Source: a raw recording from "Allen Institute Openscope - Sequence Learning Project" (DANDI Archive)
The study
Head-fixed mice on a running wheel passively watch three 2 s greyscale natural movie clips (A, B, C) while two-photon microscopy images four visual cortical areas at two depths each. Random-order sessions come before and after training sessions, in which A-B-C repeats for 50 min, followed by 20 min of random order.

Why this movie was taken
It is one of many recordings collected to study prediction of learned sequences across areas; nobody chose it for what it shows. It covers repeats 434-444 of 500, about 43 min into a training session, with two earlier training sessions on record. Awake female mouse 688426 (148 days; Cux2-CreERT2;Camk2a-tTA;Ai93) expresses GCaMP6f, brighter when a cell fires, in upper-layer excitatory neurons. Anteromedial visual cortex (AM), 255 µm deep. Left: fluorescence. Right: same field as dF/F against each pixel's median in this clip, 0% black to +67% white. There are 142 frames over 59.32 s, about 0.42 s apart, each averaging 4 raw frames; pixels 1.2 µm. Smoothed; motion-corrected by the authors; no bleaching correction. Flickering speckle is noise. Clips run back to back: A starts at 2.8 s and every 6 s after, B 2 s and C 4 s later. Running (3 s means): none until 18 s, up to 22 cm/s at 18-30 s, 0-1 until 48 s, then 3, 32, 18 and 6 cm/s.

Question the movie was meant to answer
Which cells change in fluorescence, when, and does this relate to clip, sequence position or running?

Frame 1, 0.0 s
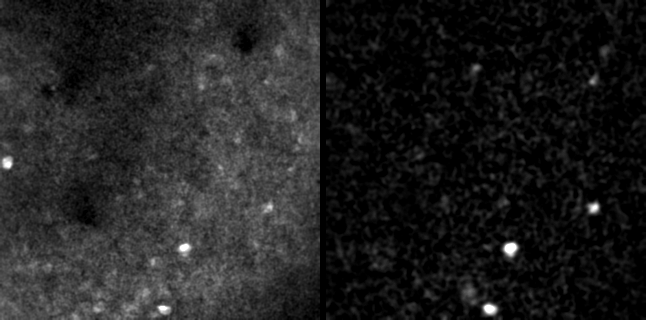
The tissue is a thin optical plane through the upper layers of AM, a higher visual area, where Cux2-lineage excitatory neurons carry GCaMP6f among unlabelled cells, dim neuropil and vessels, probably the dark gaps. When a neuron spikes, calcium enters through voltage-gated channels and binds the sensor. Fluorescence rises within tens of milliseconds and decays over several hundred, so each 0.42 s frame reports recent firing rather than single spikes. These cells combine visual and recurrent cortical input with top-down and neuromodulatory signals that vary with arousal and locomotion. After hundreds of A-B-C repeats, the recording asks whether firing follows a clip, its place in the learned order, or running.

By the stated timing, clip B is about 1.2 s in and the mouse is still. Activity is sparse: two neurons in the lower field are far above their medians, a third to their right is clearly raised, and a few others are faintly so, while most of the plane stays near baseline. These cells may be responding to B, but one frame cannot separate that from spontaneous firing. The bright cell at the left edge shows no matching dF/F signal, so its brightness is its usual level, perhaps from high expression or sustained calcium, rather than a new burst.

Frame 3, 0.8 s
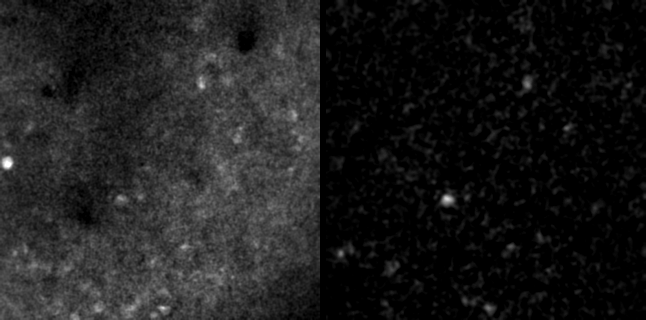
The active set turns over as clip B gives way to C: the three neurons bright earlier have largely stopped firing, and a different cell takes over. All three fade together, still visible at 0.4 s and close to baseline by 0.8 s. That fall fits calcium being pumped out and buffered while GCaMP6f releases it, with little new spiking to replace it. Their shared decay suggests bursts that ended at about the same time, perhaps driven by one moment in B, though coincidence remains possible.

Meanwhile a neuron left of centre, beside a dark gap, rises faintly at 0.4 s and further by 0.8 s, so it probably kept firing over both frames. A weaker cell in the upper field also rises at 0.8 s. C begins only at about 0.8 s, so the first neuron's rise started before it. Late-B drive, anticipation of C or spontaneous firing could each explain this, and only later repeats can separate them. The mouse is still, so running is an unlikely cause.

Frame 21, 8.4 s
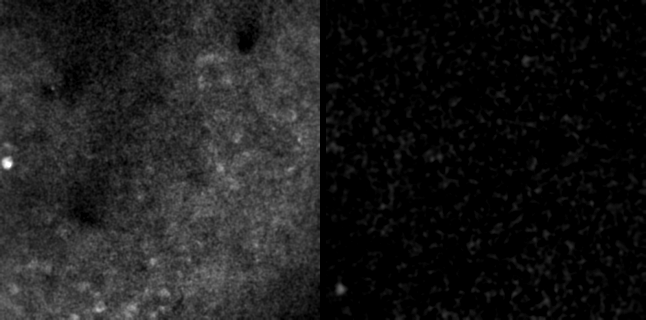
AM firing stays sparse but not random in membership: two of the three first-frame neurons fire again, now in late C rather than B. The neuron left of centre peaks at 2.1 s, inside C, and stays raised to 3.4 s. At 2.5 s the lower neuron of the first frame bursts again, dips and recovers by 3.4 s, while its right-hand companion and an upper cell are raised at 2.5-2.9 s. Four neurons are therefore co-active across the end of C and the start of A. Because the rises begin before A, late-C drive, anticipation or recurrent excitation fits better than A onset.

Two bottom neurons rise at the end of A (4.6 s), are both strong at 5.0 s, just into B, and fade by 5.9 s. In the next C the left-of-centre neuron stays quiet, which weakens C as its reliable cause. Instead a lower-left neuron bursts at 7.6-8.0 s beside a weaker left-edge cell, and a bottom neuron rises faintly 1.2 s into C. Only the weak lower-left signal remains at 8.4 s. Without running, fluctuating recurrent input or arousal could be gating weak visual drive.

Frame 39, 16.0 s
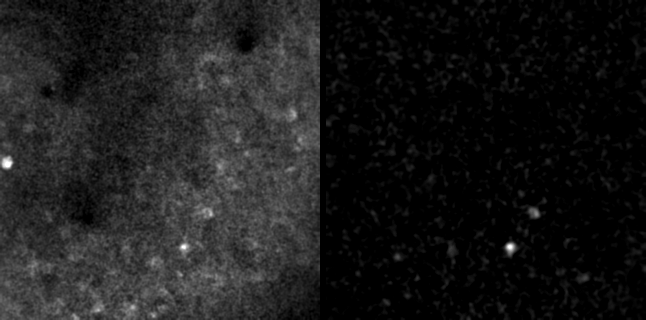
AM falls quiet after one lower-left neuron bursts again at the start of A (8.8 s), then two episodes of firing follow in different places. From 9.3 s to the start of B only faint lower-left cells rise. By 12.2 s, late in B, a neuron above the steady left-edge cell begins to rise; it peaks at 13.0 s, just into C, and is back to baseline by 14.7 s. The first-frame neurons stay quiet at 12.2 s, a similar moment of B, so B did not reliably drive them.

One of them, the lower-central neuron, starts firing again at 13.9 s, 1.1 s into C, and climbs to a peak around 14.7 s as C ends. It stays high through 16.4 s, far longer than one calcium transient, so spiking must have continued into A. It also fired across the previous C-A switch but one (2.5-3.4 s), yet not at 8.8 s, so the transition is neither its trigger nor sufficient. A weaker neighbour joins at 15.6 s. The bottom neuron that rose 1.2 s into the last C is faintly up again at 13.9 s. The mouse is still at rest; fluctuating recurrent excitation or arousal may set which cells fire.

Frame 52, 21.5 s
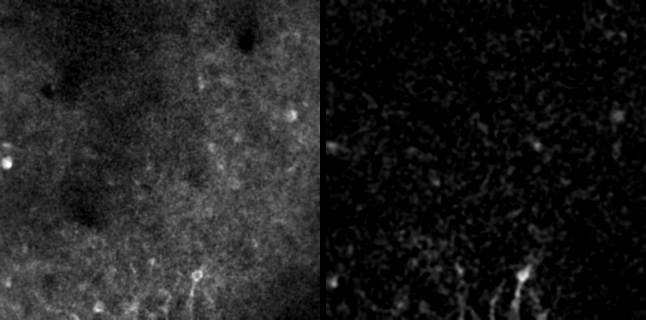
AM keeps passing brief firing from cell to cell, and the switch to running brings no field-wide rise. The lower-central neuron keeps spiking through A and nears baseline by 17.7 s. During B a bottom neuron bursts strongly from 17.2 s, before running is recorded, and one beside the upper-right dark gap follows at 18.1 s. The right-hand first-frame neuron peaks at 19.4-19.8 s, in C. At 20.6 s several more rise together, late in C. They include the bottom neuron already raised in the second half of two earlier Cs (8.0 and, faintly, 13.9 s), a first hint of a cell tied to a moment in C. These largely fade by 21.5 s, early in A.

A comb of thin processes at the lower edge lights at 17.7-18.1 s and dims. At 21.0 s a ring-shaped soma beside it brightens, its dark centre suggesting a nucleus excluding GCaMP6f, and by 21.5 s the same processes are bright again. The resting cells around them do not blur or shift, so this is probably calcium in one neuron's soma and dendrites, with more than one neuron possible. A right-hand soma visible at rest is also brighter from 21.0 s, after running begins.

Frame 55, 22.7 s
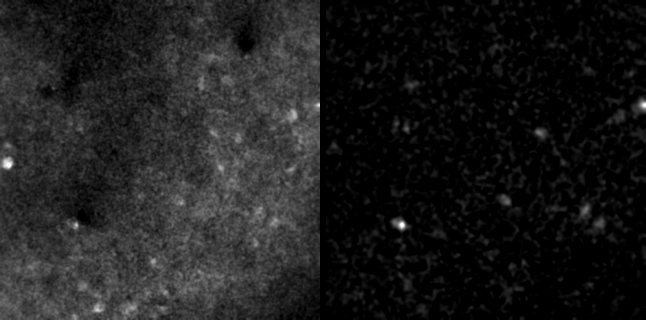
AM firing moves from the lower field to scattered cells higher up, all within clip A and while the mouse runs. The ring-shaped soma and its processes fade sharply together by 21.9 s and are essentially gone by 22.3 s. Calcium clearing from one neuron's soma and dendrites would do this, and the other resting cells stay in focus, so a shift of the whole plane is less likely.

A cell in the lower-left corner, raised late in the A at 10.1 s, is raised again from 21.5 to 22.3 s, modest evidence that it favours A. A central neuron rises at 21.9 s, holds at 22.3 s and is falling at 22.7 s, as expected of a short burst. A cell beside the lower-left dark gap is faint at 22.3 s and strong at 22.7 s, when a right-edge cell also brightens and two weaker right-hand cells join. These last rises come about when A ends, so late-A drive, anticipation of B or running-related arousal could each contribute. The right-hand soma that brightened at 21.0 s stays up, but most neurons remain near baseline: running is not exciting this plane uniformly.

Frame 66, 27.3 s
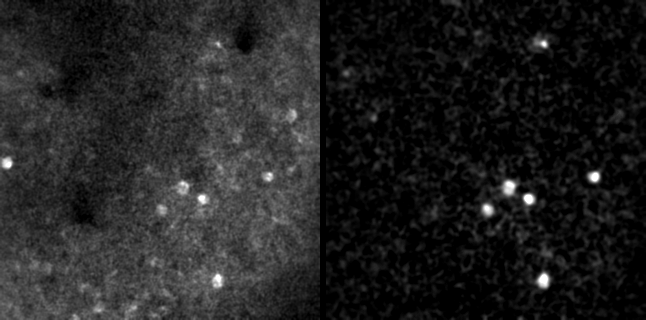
AM firing thins out in B, passes through small groups in C, then recruits scattered neurons together early in A. The central neuron fires again at 24.0-24.4 s beside a weaker neighbour, and a lower-left cell rises. A branching patch near the bottom, different in shape from the earlier processes, is probably dendritic. A lower-right neuron, also active late in the last C (20.6 s), bursts at 24.8 s as C begins, with a lower-left cell close behind.

The bottom neuron that rose at 8.0, 13.9 and 20.6 s fires again at 26.1 s, 1.3 s into C, and an upper-central neuron peaks at 26.5 s, having also risen late in the last C. Both look tied to the second half of C.

One central neuron is already firing at 26.9 s. By 27.3 s, 0.5 s into A, six signals are raised: three close together in the centre and one each to the right, near the bottom and beside the upper-right dark gap. The background also rises by about 3%, so a shared drive is likely: A onset, recurrent excitation or arousal from the run just ending. Four cells were co-active around the C-A switch near 2.5-2.9 s at rest, so running is not required for a group.

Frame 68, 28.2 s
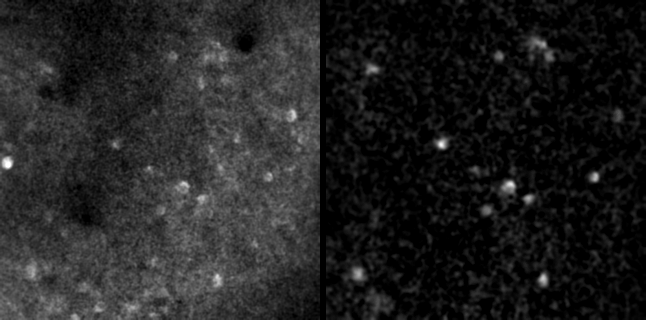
The group of neurons raised early in A stays active for about another frame, then winds down as other cells take over, while running falls to a mean of about 3 cm/s. Four of them (two central, one to the right, one near the bottom) hold nearly the same level from 27.3 to 27.8 s, so they kept spiking, and all lose about half of it by 28.2 s, about 1.4 s into A. This shared fall supports a common drive that ended, after which pumps and buffers clear the calcium.

The upper central neuron behaves differently: it drops almost to baseline at 27.8 s and returns at 28.2 s. Its close neighbours stay bright in that same frame, so two separate bursts with fast clearance fit better than a focal shift, although a soma at the edge of the plane could still behave this way.

By 28.2 s, a neuron left of centre and one at lower left rise, with weaker cells higher up. The signal beside the upper-right dark gap, which I counted as a neuron, now looks streaked and diffuse, so it may be neuronal processes. The faint background rise persists, as expected if surrounding neuropil shares the activity.

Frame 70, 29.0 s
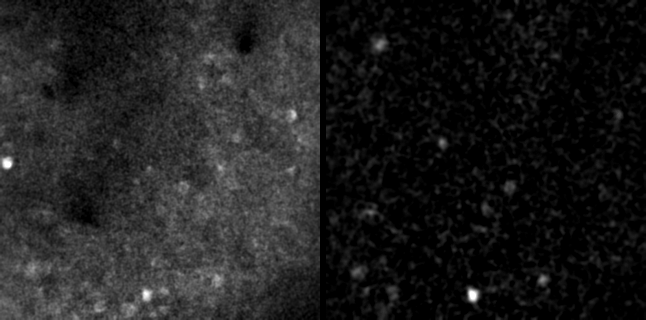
AM's shared burst ends within late A, and firing narrows to a few cells as A gives way to B. The right-hand neuron and the brighter central one lose most of their signal by 28.6 s, while the bottom-right neuron dims more gradually. Calcium clearance with few new spikes could explain these falls. The neuron left of centre stays well raised at 28.6 s and fades only by 29.0 s, so the cells are not all switched off together. The streaked signal beside the upper-right dark gap almost vanishes in one frame, which still fits processes or a focal change.

A different bottom neuron is already raised at 28.6 s and very strong at 29.0 s, about 0.2 s into B. Its rise starts around the A–B switch, too close at this sampling to separate late-A drive, anticipation or B onset. At upper left, one neuron fades as a higher neighbour remains raised. Running has dropped to a mean of about 3 cm/s, so waning arousal could contribute to the overall decline. In other recordings, AM neurons vary widely in their running dependence and on average are less active at higher speeds during stimuli [PMC8967903], so a peak as the run subsides is not surprising.

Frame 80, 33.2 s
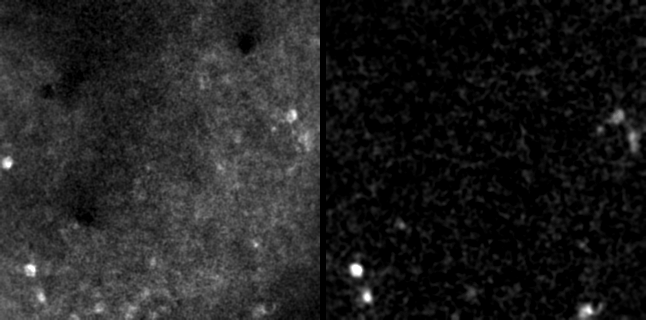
AM falls nearly silent through late B and C, then recruits a new lower-field group around the start of A, now with the mouse at rest. A second bottom neuron peaks at 29.4 s, just after the one bursting at 29.0 s, and both are near baseline by 30.3 s. The first fires weakly early in C (31.1 s) and clears by 32.0 s, when almost nothing is raised. This lull follows the end of running, so falling arousal may contribute, though similar lulls occurred at rest earlier.

A lower-left neuron bursts late in C (32.4 s), before A begins, and peaks at 32.8 s. At that switch the same bottom neuron fires strongly for one frame, while a neighbour of the lower-left cell and a bottom-right cell begin to rise. By 33.2 s the neighbour is very strong and the right-hand soma brightens again, beside an elongated right-edge signal that could be processes. A group around A onset therefore recurs without running, but it starts before A and the central cells of the 27.3 s group stay quiet. A onset, its anticipation, or spontaneous recurrent activity remain possible.

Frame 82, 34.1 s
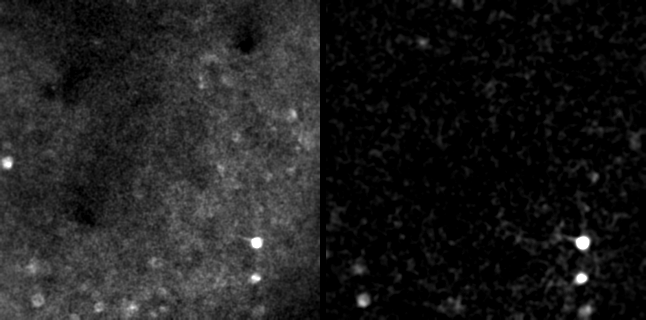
AM hands firing from the group raised around A onset to two lower-right neurons within the same clip, with the mouse at rest. Both are near baseline at 33.2 s and strongly raised by 33.7 s. The upper one is the cell that burst in C at 20.6 and 24.8 s, so it is not an A cell; the lower one is active here for the first clear time. The upper climbs further by 34.1 s, about 1.3 s into A, and the lower holds its level, so both probably kept spiking. A short process now shows beside the upper soma, probably a dendrite carrying calcium from backpropagating spikes or local entry.

Meanwhile the strongest lower-left neuron fades over both frames, as expected when calcium clears. The lower cell of that group also fades while a ring-shaped soma about 9 µm away climbs, so firing passes between adjacent neurons rather than one cell being displaced. The elongated right-edge signal nearly vanishes and the right-hand soma dims towards its resting level. Shared input or recurrent excitation could recruit the lower-right pair; A alone has not done so reliably.

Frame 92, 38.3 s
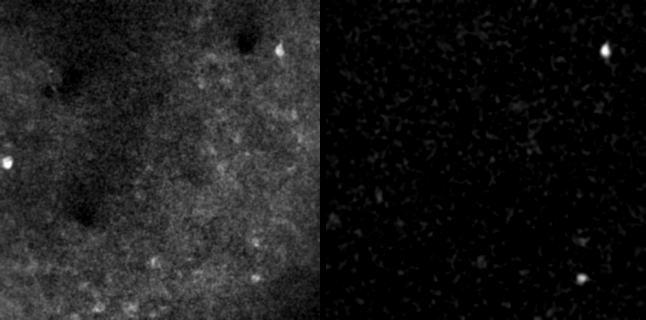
AM sustains firing in a small group across the A–B switch, then lets it run down around the B–C switch while the mouse rests. The lower-right pair stays very bright from late A through 35.8 s, too long for one brief burst, so both neurons probably kept spiking into B. A left-edge neuron below the steadily bright cell joins by 34.9 s, about 0.1 s into B, and a bottom neuron, weak at first, is strong by 35.3 s.

The lower neuron of the pair already dims at 36.2 s, and the upper one and the left-edge cell by 36.6 s. By 37.0 s, 0.2 s into C, the upper neuron, left-edge cell and bottom cell have fallen well below their peaks, while the lower neuron fades more slowly and is still raised at 38.3 s. Decline starting before C suggests waning shared or recurrent drive rather than suppression by C, with cell-specific spiking or clearance setting each tail.

A lower-central neuron is moderately raised early in C and gone by 38.3 s, when the neuron beside the upper-right gap, last active across B–C at 18-19 s, bursts late in C. Activity outlasting A argues against strict clip coding.

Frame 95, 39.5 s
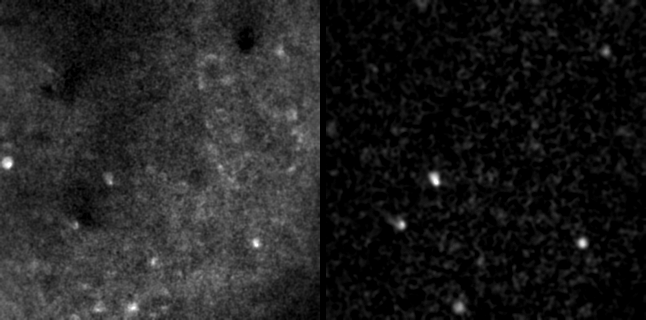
AM again recruits scattered neurons early in A, the third repeat running, and again at rest. The neuron beside the upper-right gap is brightest at 38.7 s, just before A, with a faint process below it that is probably a dendrite. It is still very bright at 39.1 s and drops sharply by 39.5 s, as expected when spiking stops and calcium clears.

The upper neuron of the lower-right pair, almost at baseline late in C, fires again by 39.1 s (0.3 s into A), while its lower partner's long tail finally disappears. The pair is therefore not locked together. A neuron left of centre is weak at 39.1 s and strong at 39.5 s, joined by a lower-left cell beside the gap and a bottom cell.

The upper lower-right neuron has now fired in two successive As, but it starts about 0.6 s earlier this time and also burst in two Cs (20.6 and 24.8 s). That looks more like an excitable cell with bouts of activity than A-related drive. Its companions differ too. A onset, or its anticipation, may bias recurrent activity without fixing who fires; chance remains possible.

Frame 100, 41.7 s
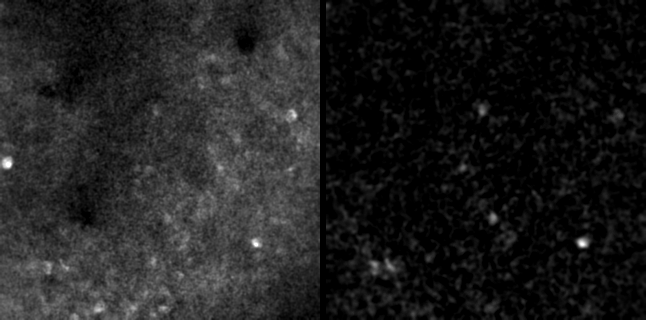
AM's early-A group winds down cell by cell before A ends, leaving one lower-right neuron to carry firing into B, still at rest. The neuron left of centre fades from 40.0 s as the lower-left cell beside the gap peaks; both are gone by 40.8 s, about when B starts, as expected when calcium clears without new spikes. A left-edge neuron is raised only at 40.0 s.

The lower-right neuron dims at 40.0 s, then climbs to a new peak at 41.2 s and is still high at 41.7 s, so it probably resumed spiking. It now spans the A–B switch in two successive repeats, this time without its former partner. Because it also burst in C earlier in the recording, a cell-specific active spell explains this at least as well as sequence-locked drive.

At 40.0-40.8 s a weak signal returns where the ring-shaped soma fired at 21.0 s, and a thin streak runs through it at 40.8 s. A star-shaped central soma with thin processes rises at the same time. Resting cells nearby are not blurred or displaced, so these are probably somata and dendrites filling with calcium. At 41.7 s, mid-B, two central neurons and two lower-left cells rise weakly.

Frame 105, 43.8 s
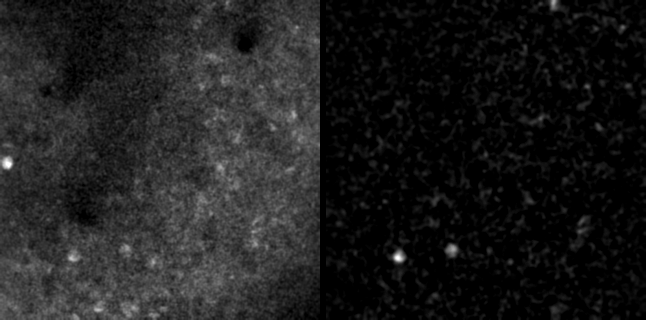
AM recruits a brief group late in B, then passes firing to two lower-left neurons around the B–C switch, with the mouse at rest. The weak signals at 41.7 s strengthen together by 42.1 s, and the lower-left patch resolves into two neighbouring somata. The lower-right neuron meanwhile falls from very bright to about a third of its level in one frame. It fell just as steeply after its burst at 20.6 s, and resting cells hold their brightness here, so an end to spiking with ordinary calcium clearance is enough to explain it.

The central cells largely fade by 42.5 s, while one lower-left soma stays bright. By 42.9 s it dims as an adjacent soma rises and another neuron to their right bursts. C began only 0.1 s before, so a visual response to C is unlikely to be the whole cause; late-B drive, anticipation or recurrent excitation fits better. The adjacent soma peaks at 43.3 s, after its partner, and both decline by 43.8 s, suggesting staggered bursts.

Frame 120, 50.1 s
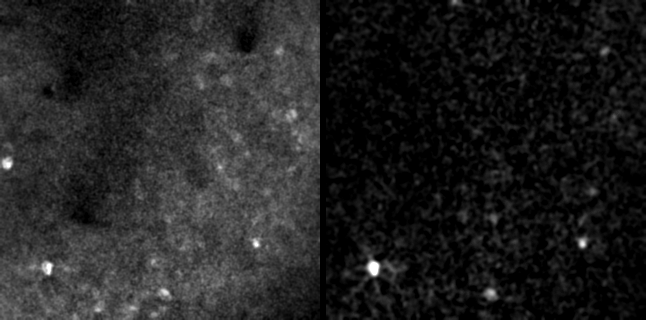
AM stays sparse through one full repeat, with firing passed between single neurons, then recruits several cells in C as the mouse begins to move. Late in C (44.6 s) the brighter lower-left soma has cleared, while the neuron to its right is brighter than at 43.8 s, so it probably spiked again. A then starts almost silent: only a faint lower-left cell is up until 45.9 s, when a neuron left of centre becomes strong. No early-A group forms. The lower-right neuron is quiet at 47.1 s, just into B, so its firing across A–B did not recur, although a separate bottom-right cell is moderately active from then on.

The neuron beside the upper-right gap is very bright from 48.0 s and declines through C. At 50.1 s, 1.3 s into C, the lower-right neuron fires again and a lower-left soma bursts with radiating processes, probably dendrites carrying calcium. The bottom cell that joins them is the one raised at the same stage of C at 8.0, 13.9, 20.6 and 26.1 s, so C-related drive now looks credible for that neuron, though it skipped the last three Cs. A one-frame background rise of about 3% accompanies the burst without blurring resting cells, suggesting neuropil activity or arousal.

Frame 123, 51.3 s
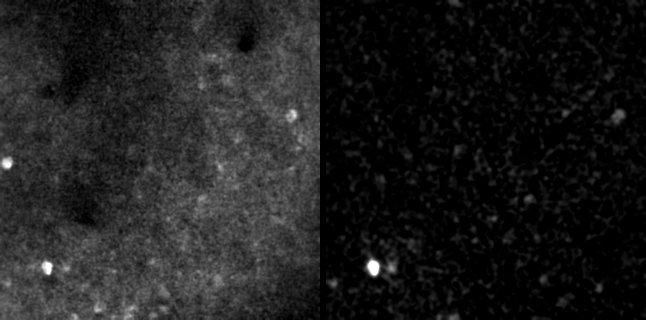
AM lets most of its late-C firing go and enters A with one persistently active neuron and a few weak ones, as the mouse goes from slow movement into faster running. The lower-right and bottom cells drop to near baseline by 50.5 s, before A begins, so A onset did not end their activity. The lower-left neuron stays very bright throughout, probably by continued spiking, though clipping hides its course. Its radiating processes fade by 50.9 s, perhaps because thin dendrites clear calcium faster than the soma, or because focus shifted.

Its right-hand neighbour rises at 50.5 s, peaks around 50.9 s and dims by 51.3 s. A right-edge neuron climbs gradually from late C, while a lower-central one rises briefly at the C–A switch. By 0.5 s into A, no strong group like that at 27.3 s has formed, so neither A onset nor early running reliably recruits one. The slight background rise at 50.1 s did not persist, giving no sign of sustained neuropil activation.

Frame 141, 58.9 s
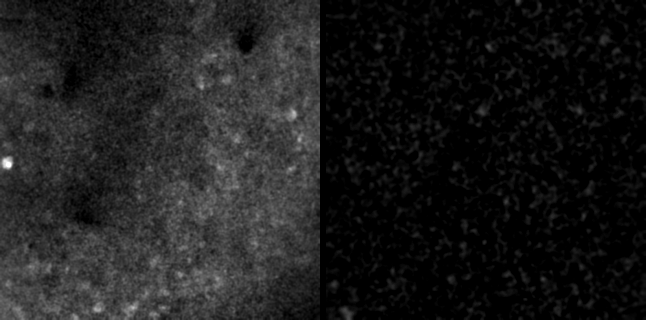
AM remains sparse through the fastest running and ends nearly quiet. By 52.6 s, late in A, the very bright lower-left neuron has lost most of its signal, as calcium clears without much new spiking. The right-hand soma that brightened in the first run stays raised again, so it may follow running or arousal; most cells do not. During B (53.9 s) a different lower-left neuron is very strong beside a weaker neighbour, and both clear by 55.1 s with the mouse still running. A branching, probably dendritic, signal lights briefly at the bottom at 55.5 s.

Late in C (56.4 s) the upper-central neuron seen late in C at 20.6 and 26.5 s fires again, while a bottom-edge neuron bursts strongly across the C–A switch. At 57.2 s, 0.4 s into A, the bottom neuron of the 27.3 s group bursts at almost the same point of A. The lower-left corner cell, raised in A at 10.1 and 21.5 s, fires in both of these As too, lasting into B once. So a few cells may have weak, unreliable clip preferences, within activity that otherwise shifts from cell to cell. An upper-central neuron to the left of the midline also bursts at 58.1 s, and by 58.9 s, just into B, almost nothing remains.

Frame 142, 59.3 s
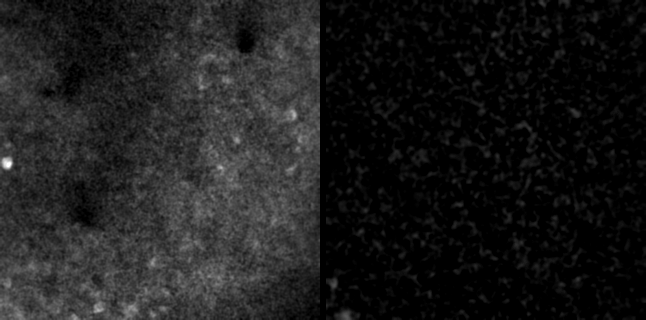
AM stays nearly silent about 0.5 s into B, with no neuron starting a clear burst while the mouse's running slows. The lower-left corner cell, active in both recent As, has fallen from its 58.1 s peak to a weak residue, as expected while GCaMP6f releases the last calcium. A faint signal at the bottom edge could be another cell or a border effect of motion correction. The other faint patches do not exceed the flicker between frames.

The silence says only a little about B. In the previous B the lower-left neuron was still at baseline at this stage and became strong only 1 s after onset, and the three first-frame neurons were also seen more than a second into B. What can be said is that B's onset recruits no visible group here. Weak visual drive, gated by recurrent activity or arousal, probably leaves most of these neurons below firing threshold on any one repeat. About ten repeats with changing running cannot rule out sparse or unreliable clip or sequence tuning; that would need averaging across all 500.

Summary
Cux2-lineage excitatory neurons in upper-layer AM fire sparsely here. Spikes admit calcium, GCaMP6f brightens, and the signal falls by about half per 0.42 s frame as calcium clears. Visual and recurrent input, with arousal, probably set which few neurons reach threshold.

Three neurons are raised in B at 0.0 s; two of them fire again around the end of C (2.5 s), and one from 13.9 to 17 s. During the first run (18-30 s) firing stays cell-specific, with a soma and its probable dendrites lighting together at 21.0-21.5 s. As that run subsides, six signals rise together early in A (27.3 s), though one may be processes. After a near-silent C at 32.0 s, other groups form around the next two A onsets (32.8-33.2 and 39.5 s), at rest. A lower-right neuron stays active across A–B twice (34-36 and 40-42 s). During the final run a lower-left neuron fires across C–A, and by 59.3 s the plane is nearly silent.

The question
Partly. Which cells change, and when, is clear: scattered neurons burst for about one to a few seconds. As a population they show no detectable clip timing: the number of active signals does not cluster by phase of A-B-C. Early-A groups at 27.3, 33.2 and 39.5 s have mostly different members, and none forms at 45 s. A few single cells are better candidates. A bottom neuron is raised 1.1-1.8 s into C in five of ten repeats (8.0, 13.9 faintly, 20.6, 26.1, 50.1 s), and an upper-central one late in C in three (20.6, 26.5, 56.4 s). Running does not track the number of active cells, and the busiest periods come as the first run subsides (27-30 s) and at rest (33-36 s). In other recordings AM neurons vary in running dependence and are on average less active at higher speed [PMC8967903]. One right-hand soma is brighter during and after both runs, but two runs cannot establish a link. Learning cannot be tested from this clip.

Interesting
1. Clip C may drive a few cells. In two other recordings of this mouse's same field, what is probably the same upper-central cell again fired mainly in C, including a session in random order before training. That favours the clip over its place in the sequence. Moderate confidence for this cell, low to moderate for the bottom neuron, which was inconsistent there. Test: align the neurons across sessions and average all presentations of C.

2. Some neurons stay active for seconds, outlasting a clip: the lower-right neuron (34-36, 40-42 s, with bursts in C at 20.6 and 24.8 s) and a lower-left one (50-52 s). Recurrent excitation or a slow change in excitability could sustain them. Moderate confidence in prolonged firing, low in the cause. Test: deconvolve the full session, then record spikes or manipulate local excitation.

3. The left-edge cell stays bright from 0.0 to 59.3 s without a clear dF/F burst, and was bright in the earlier recordings too. It could have high GCaMP6f expression with sensor in the nucleus; elsewhere nucleus-filled neurons respond less [PMC9699699]. Sustained high calcium is the alternative. Confident it is steady, unsure why. Test: check for nuclear filling in a z-stack and compare calcium-dependent with isosbestic excitation.

